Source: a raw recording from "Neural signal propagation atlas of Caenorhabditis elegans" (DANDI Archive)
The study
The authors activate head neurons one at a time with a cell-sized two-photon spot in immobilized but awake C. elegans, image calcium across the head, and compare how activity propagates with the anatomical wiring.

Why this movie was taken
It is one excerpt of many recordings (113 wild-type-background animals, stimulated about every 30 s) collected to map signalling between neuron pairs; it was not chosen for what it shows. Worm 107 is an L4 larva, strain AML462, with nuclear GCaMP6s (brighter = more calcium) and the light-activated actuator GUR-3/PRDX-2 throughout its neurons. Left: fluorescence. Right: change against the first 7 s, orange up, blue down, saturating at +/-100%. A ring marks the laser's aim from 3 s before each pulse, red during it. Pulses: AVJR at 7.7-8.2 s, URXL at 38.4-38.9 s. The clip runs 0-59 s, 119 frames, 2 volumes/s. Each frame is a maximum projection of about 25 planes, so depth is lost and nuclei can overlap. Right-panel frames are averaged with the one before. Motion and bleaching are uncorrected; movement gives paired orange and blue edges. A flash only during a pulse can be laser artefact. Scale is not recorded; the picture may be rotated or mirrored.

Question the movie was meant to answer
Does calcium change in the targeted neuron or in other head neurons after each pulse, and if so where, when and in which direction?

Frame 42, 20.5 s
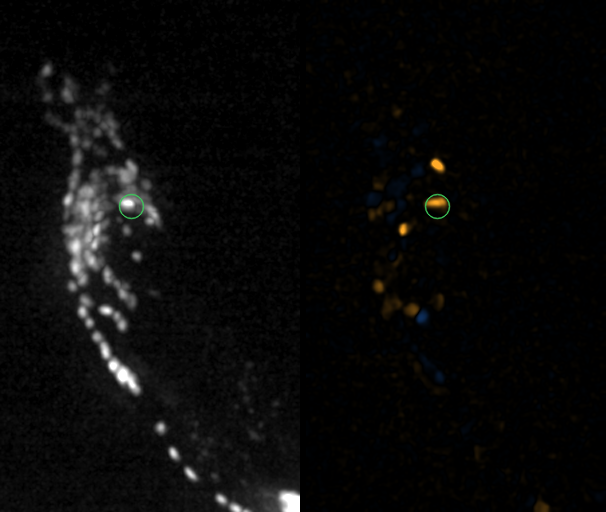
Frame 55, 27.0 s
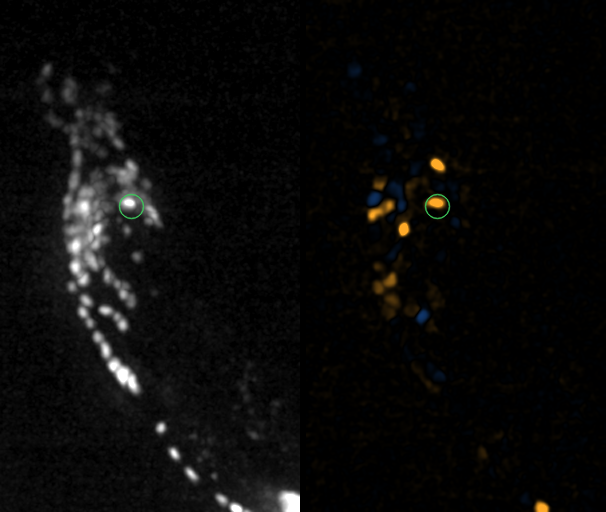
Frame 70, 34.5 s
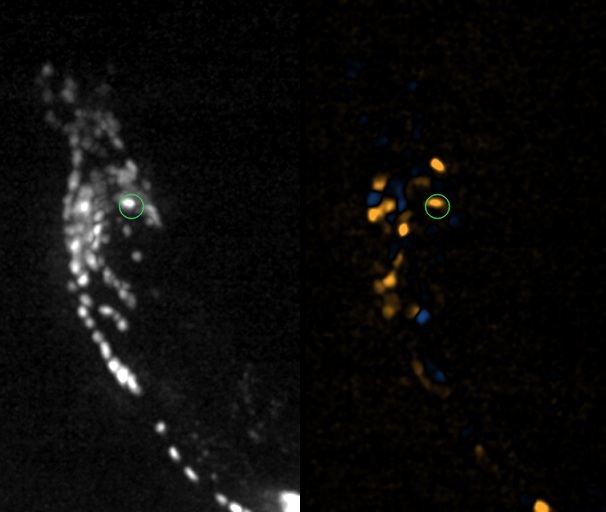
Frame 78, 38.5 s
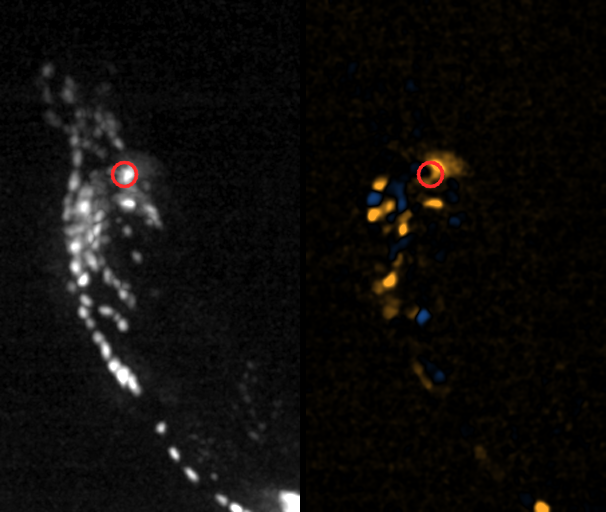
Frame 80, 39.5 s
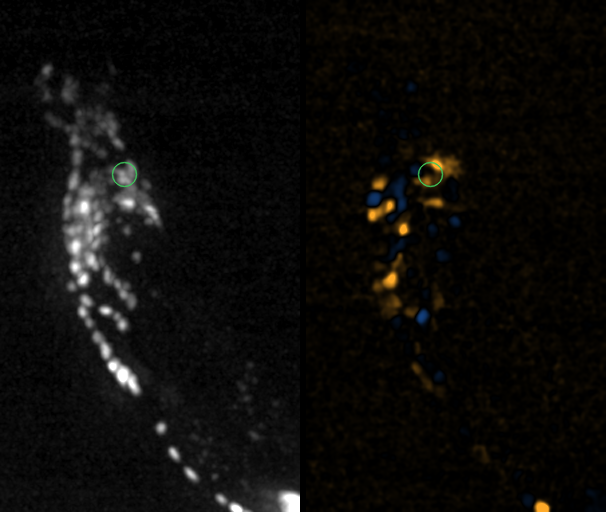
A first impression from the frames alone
Near-synchronous, long-lasting recruitment from head to ventral cord 8-9 s after one pulse. Seen: widely separated nuclei begin rising within about 16-17.5 s, and others join over the next seconds. Several remain raised at 59 s, about 50 s after a 0.5 s pulse. Established: immobilized worms show spontaneous, persistent population states. Inference: the pulse may have tipped the network into another state, so a single-neuron stimulus could have a state-level effect that pairwise signalling maps do not capture. A chance transition is equally possible.

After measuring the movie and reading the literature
Delayed, lasting group activation after one laser pulse
In one worm, 11 of the 16 head and nerve-cord spots that brightened after a half-second laser pulse aimed at one neuron began 7.5-10.5 s later and mostly stayed bright, but a single clip cannot show that the pulse caused it.

Two tests the claim most needs could not be run: whether such events cluster after AVJR pulses in this worm's full recording, and whether they occur as often without stimulation. Cause is therefore untested.

What is seen is solid for one trial. Under one rule applied to 85 regions, 16 brighten. None starts before 7.5 s after the pulse; 11 start at 7.5-10.5 s, including one ventral-cord nucleus at the frame edge, and ten fall within 2.5 s, which no uniform draw of 5,000 matched. This shows synchrony, not cause. A shorter-window rule found only 2 of 77 and no significant clustering (p=0.20); it misses slow risers. Climbs are staggered, with half-rise times over nine seconds. Most hand-checked cells keep about half or more of their rise to the end.

A dim nucleus at the ring's edge starts 1.5 s after the pulse and fades while the others stay up. It may be AVJR. The ring-centre nucleus, which starts with the remote group, is nearer the aim point, and in other movies nuclei near the aim are often 5-9 s late. The target's identity therefore remains open.

Only 4 regions fall, at 0-7 s and not together; two decline from the start. An opposed-group command switch is thus only partly supported, and with 69 regions not rising the event is not shown to be brain-wide. Known command states in immobilized worms do span head and cord (PMC7014571), and the source paper links AVJR to AVDR. A state-type switch remains my best reading at 0.6, pulse contribution 0.5.

Other movies help little. Delayed groups of two or more followed 5 of 12 pulses against 0 of 6 pseudo-pulses, suggestive but not significant and not AVJR-specific. Worm 95 is the one close match.

Could processing make this? Motion is at most 0.2 px. Maximum projection can merge nuclei at different depths, so identities and cell counts are uncertain, and neighbouring regions may share light, but it cannot make distant regions start together. Two-frame averaging in the right panel and in checks blurs onset by about half a second; checks used unaveraged fluorescence. Contrast clipping flattens five plateaus. The 59-s excerpt hides how often such events happen without this pulse, and the URXL pulse at 38.4 s complicates late persistence.

Nearest opened work is PMC7014571; what remains new is one unrepeated instance.

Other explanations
1. Spontaneous coordinated event after the pulse by chance (about 0.35). For: common in immobilized worms, long delay, decline before pulse in two cells. Against: none of 16 risers starts before 7.5 s and a prompt ring nucleus precedes them; pseudo-pulse comparison favours pulses but is not significant.
2. Ring-centre nucleus is AVJR with a slow autoresponse and the early nucleus is a neighbour (about 0.3, raised). For: it is nearer the aim point (about 4 against 8 px). Nuclei near other rings are often late: ADAL 5.25 and 6.0, ASHR 6.0, OLLR 5.25, URXL 4.75, URYDL 7.5, MI 9.0 s; prompt ones are OLQDR 0.0, M1 2.0, unidentified 2.5 and 3.5 s. Against: it starts with remote cells. This would make AVJR part of the group and the 8 s gap partly its own.
3. Parallel pairwise propagation without a state switch (about 0.3). For: few fallers, staggered climbs. Against: synchrony, persistence.
4. Artefact (under 0.03). Checks.
Rivals overlap and need not sum to one.

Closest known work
Nearest opened: PMC7014571: forward/reverse command states spanning head and ventral cord in immobilized worms. Same: coordinated head-to-cord activity. Differs: not triggered by a single-neuron pulse in passages read. 
PMC10632145 (opened): same dataset; AVJR drives AVDR; state named as a source of variability. Differs: pairwise, head only.
Left as new: only one unrepeated instance of a delayed group onset after an AVJR-aimed pulse.
PMC10942262 (opened): correlated and anti-correlated command groups, virtual optogenetics compared with real results; modelling.
PMC8139836 and PMC7862714 (abstracts only): sustained motor state; model of state switching. PMC11228852 (opened by keywords): strain, nothing relevant returned.

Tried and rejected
My first draft miscounted pooled steps (63 and 20; correct 64 and 19), quoted only prompt target latencies, and implied that the falling cells switch with the group; all corrected.
Pulse flash: clear for URXL, for AVJR no larger than neighbouring-frame noise, so it does not identify the target. A +12-count point in a check may be ring contamination; not used.
A check steps were too strict; a check's short window missed slow risers, reported anyway.
Worm 16 alternates between volumes; its 23 risers in a check fell to 9 in a check, mostly 0-5 s.
Literature searches found no direct match for a stimulated whole-brain switch.

